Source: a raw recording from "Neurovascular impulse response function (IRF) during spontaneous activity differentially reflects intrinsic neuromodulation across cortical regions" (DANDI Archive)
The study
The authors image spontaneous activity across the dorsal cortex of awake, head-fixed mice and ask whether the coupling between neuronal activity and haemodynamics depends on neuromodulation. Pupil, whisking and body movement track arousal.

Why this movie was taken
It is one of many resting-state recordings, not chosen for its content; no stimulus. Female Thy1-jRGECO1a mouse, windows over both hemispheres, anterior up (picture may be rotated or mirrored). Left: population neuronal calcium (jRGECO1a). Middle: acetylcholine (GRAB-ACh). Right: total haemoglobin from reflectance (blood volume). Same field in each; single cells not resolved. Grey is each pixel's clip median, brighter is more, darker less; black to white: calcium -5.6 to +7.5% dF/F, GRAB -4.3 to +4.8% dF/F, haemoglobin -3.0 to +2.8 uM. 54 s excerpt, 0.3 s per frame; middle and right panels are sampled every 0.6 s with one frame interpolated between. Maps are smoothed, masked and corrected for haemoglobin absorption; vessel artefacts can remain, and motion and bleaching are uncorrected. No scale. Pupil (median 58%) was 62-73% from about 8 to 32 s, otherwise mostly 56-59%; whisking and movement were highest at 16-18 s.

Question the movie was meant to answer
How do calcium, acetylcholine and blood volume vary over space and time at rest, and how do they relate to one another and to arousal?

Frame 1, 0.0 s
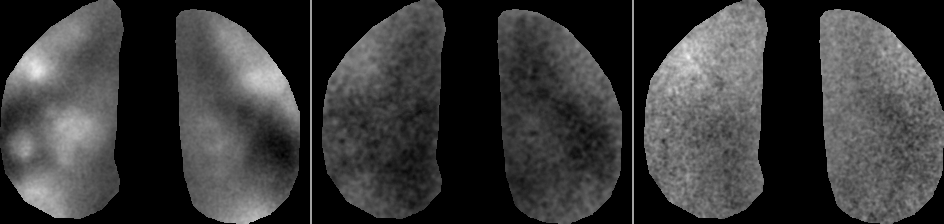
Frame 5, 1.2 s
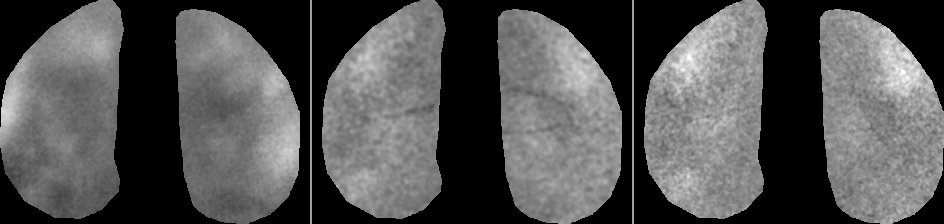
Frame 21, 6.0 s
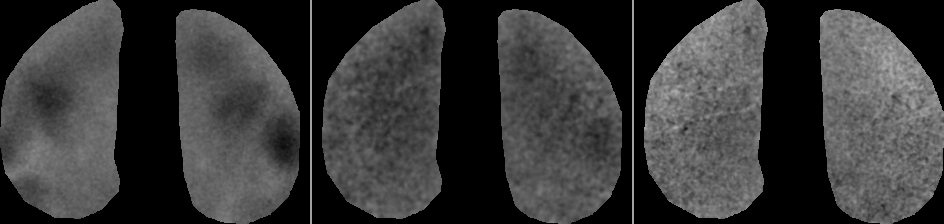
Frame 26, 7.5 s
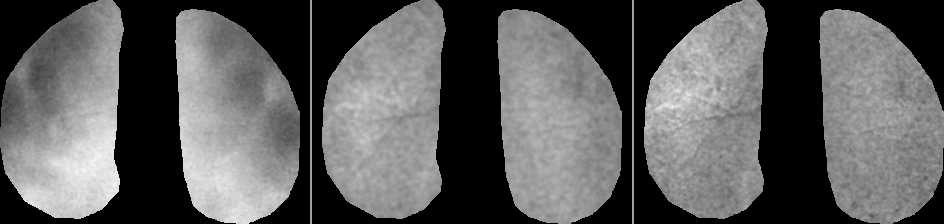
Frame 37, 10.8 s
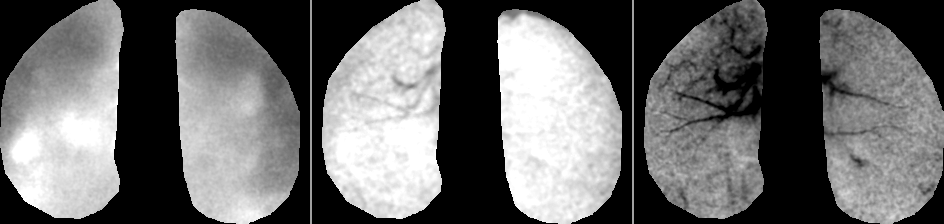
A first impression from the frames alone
GRAB-ACh carries faint local patches that match calcium patches with no obvious lag, beneath its hemisphere-wide pulses. Seen: GRAB-ACh is not only global. It is locally low where calcium is in a trough: second-hemisphere lateral cortex at 0.0, 6.0, 19.8 to 20.1 and 51.3 s, first-hemisphere lateral cortex at 32.4 s, and anterolateral cortex at 27.6 s. It is locally raised where calcium bursts: paired mid-lateral patches at 35.4 s, far-lateral second hemisphere at 41.4 s, first-hemisphere lateral cortex at 49.2 s, and the second-hemisphere anterolateral patch at 52.2 s. At 35.4 s total haemoglobin shows no clear paired rise at those sites, so the usual blood-volume crosstalk, which should lag firing by about 1 s, is a poor explanation there. Inference: either acetylcholine release or clearance is locally tied to pyramidal activity (terminal control, local cholinergic interneurons, or basal forebrain input arriving with the burst), or jRGECO1a fluorescence or another optical effect of activity leaks into the green channel. Either would matter for any analysis treating GRAB-ACh as an independent modulator of neurovascular coupling.

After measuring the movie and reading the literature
Acetylcholine map carries a faint calcium copy
In all six recordings checked, the green neuromodulator signal contained a faint, same-instant copy of local calcium activity; light leaking from the red calcium sensor is the likeliest cause but was not directly tested, so small acetylcholine patches should not be read as local release.

What could not be tested comes first. Deciding between optical leak and local acetylcholine needs a jRGECO1a-only mouse or a mutant green sensor; neither was available, and the source paper was not found. The cause below is inferred.

What is seen is firm. Beneath its hemisphere-wide pulses, the green channel carries a local, same-instant copy of calcium in 6 of 6 recordings: five from three GRAB-ACh mice and one from one GRAB-NE mouse. In this movie a 1% local calcium change brings about 0.15% in green at lag 0 and 0.02% at 0.3 s. Calcium at the same site predicts it; calcium at the mirror site does not, in 5 of 5 two-hemisphere recordings. Blood volume, processed the same way, has no such instantaneous term in 6 of 6. So neither interpolation, smoothing nor median subtraction explains it; the authors' upstream haemoglobin correction could not be undone. The first reader's 13 sites all have the claimed sign, but only 6 exceed |z| 1.5, and blood volume weakly shares the sign at all 13.

The likeliest cause, about 65%, is red-sensor fluorescence excited by the blue light. The copy has no slow tail, covers troughs and bursts, and appears with a norepinephrine sensor at about 6%. PMC11177117, describing these indicators and wavelengths, reports a 3-9% leak, uncorrected. That paper already contains the idea; only the local size and timing here are added.

Several measurements go against a pure leak. The local slope in ACh recordings is 12-20%, above that range, and grows to 25-44% at broad scales, while the finest scale gives 3-6%. In 2 of 5 ACh recordings it is higher when global GRAB is high. The global ACh kernel is sharp too, and a 0.2 s sensor would fit. Low sensor brightness could raise the slope, but real local ACh could as well; I give it about 25% as main cause.

Blood volume adds a second zero-lag term in 5 of 5 ACh recordings but not in the NE one. It may be correction residue or acetylcholine that covaries with dilation.

The practical message is limited to these recordings: small calcium-shaped patches in the GRAB map are not evidence of local release until a leak control is shown. The mutant-sensor mice said to be in the dataset are the obvious test.

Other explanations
1. Real local ACh tied to pyramidal activity: 25% as main cause. For: k0 2-3 times larger in 5 ACh recordings than in the 1 NE recording, scale dependence, higher k0 in high-GRAB frames in 2 of 5. Against: no slow tail, presence with GRAB-NE. Different mouse, window and sensor brightness could explain the ACh/NE difference.

2. Haemoglobin: under 5% for the sharp part. The calcium-to-HbT kernel has no lag-0 spike in 6 of 6. A separate zero-lag HbT term of about 0.4-0.8 %/uM exists in 5 of 5 ACh recordings but not in NE (0.09±0.06; -0.12±0.04). It may be correction residue or ACh that covaries with dilation; I cannot tell. Vessel-shaped GRAB patterns are visible at 13.8 and 21.6 s. HbO and HbR were not separately available.

3. Shared correction noise, aliased heartbeat or motion: about 5%. Own-side specificity and amplitude with multi-percent calcium patches argue against it locally; not excluded at broad scale.

4. Flavoprotein autofluorescence: about 2%; expected slower (established knowledge).

5. Global subtraction artefact: excluded for the main effect (gain regression, shuffle, mirror site), possible for the medial-frontal negative k0 islands.

6. jRGECO1a blue photoswitching: described as calcium-independent and not seen in that lab control; unlikely.

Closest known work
PMC11177117 (opened), nearest: jRGECO1a plus GRAB-ACh3.0, 470/565 nm, one sCMOS, dual-band filter. Same: quantifies jRGECO1a leak at 470 nm (3-9%), says it varies in time and space, uses calcium-GRAB zero-lag correlation after subtraction, leaves it uncorrected and suggests a mutant green sensor. Differs: calls it minimal; has no local lag kernel with global and HbT terms, nor a GRAB-NE comparison, in the passages read. What is left as new is only the measured local size and sharpness in 6 recordings. That the dandiset used this rig is inferred from matching wavelengths and indicators.

PMC10238096 (opened): cholinergic/noradrenergic axons share a global signal with heterogeneity; precedent for local ACh.

PMC6181368 (opened): Thy1-jRGECO1a half-decay.

PMC10272411 (opened): slow GRAB-NE decay in slice (14.5 s); no GRAB-ACh3.0 kinetics in passages read.

PMC13251989 (opened): ACh photometry, cites Lohani et al. 2022. PMC10661869 (Lohani) and PMC7606762 (ACh3.0 sensor) could not be opened.

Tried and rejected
Raw-data handling: temporal interpolation excluded from fits; clipped pixels under 0.25% per panel; panel masks align exactly. Per-pixel median subtraction and spatial smoothing cannot make an own-side, zero-lag, calcium-specific term that is absent from HbT processed the same way. The authors' upstream haemoglobin correction could mix channels and could not be undone. Each recording is a 54 s excerpt, so estimates are short-run.

Also: shuffle and time-shift nulls; sensor simulations, where tau 0.2 s was not excluded. Subtracting 0.15-0.20 x calcium nearly removes zero-lag correlation in 3 of 5 ACh recordings; Thy1_207 retains 0.12 and 0.24 at 0.20. The finest band (2.5-5 px) gave lower ACh k0 (0.03-0.06), against a scale-free leak unless noise dilutes it; NE did not drop. k0 maps between mice agree poorly (0.03, 0.34; fields unregistered). A check returned nothing and was rerun in modified form as a check.

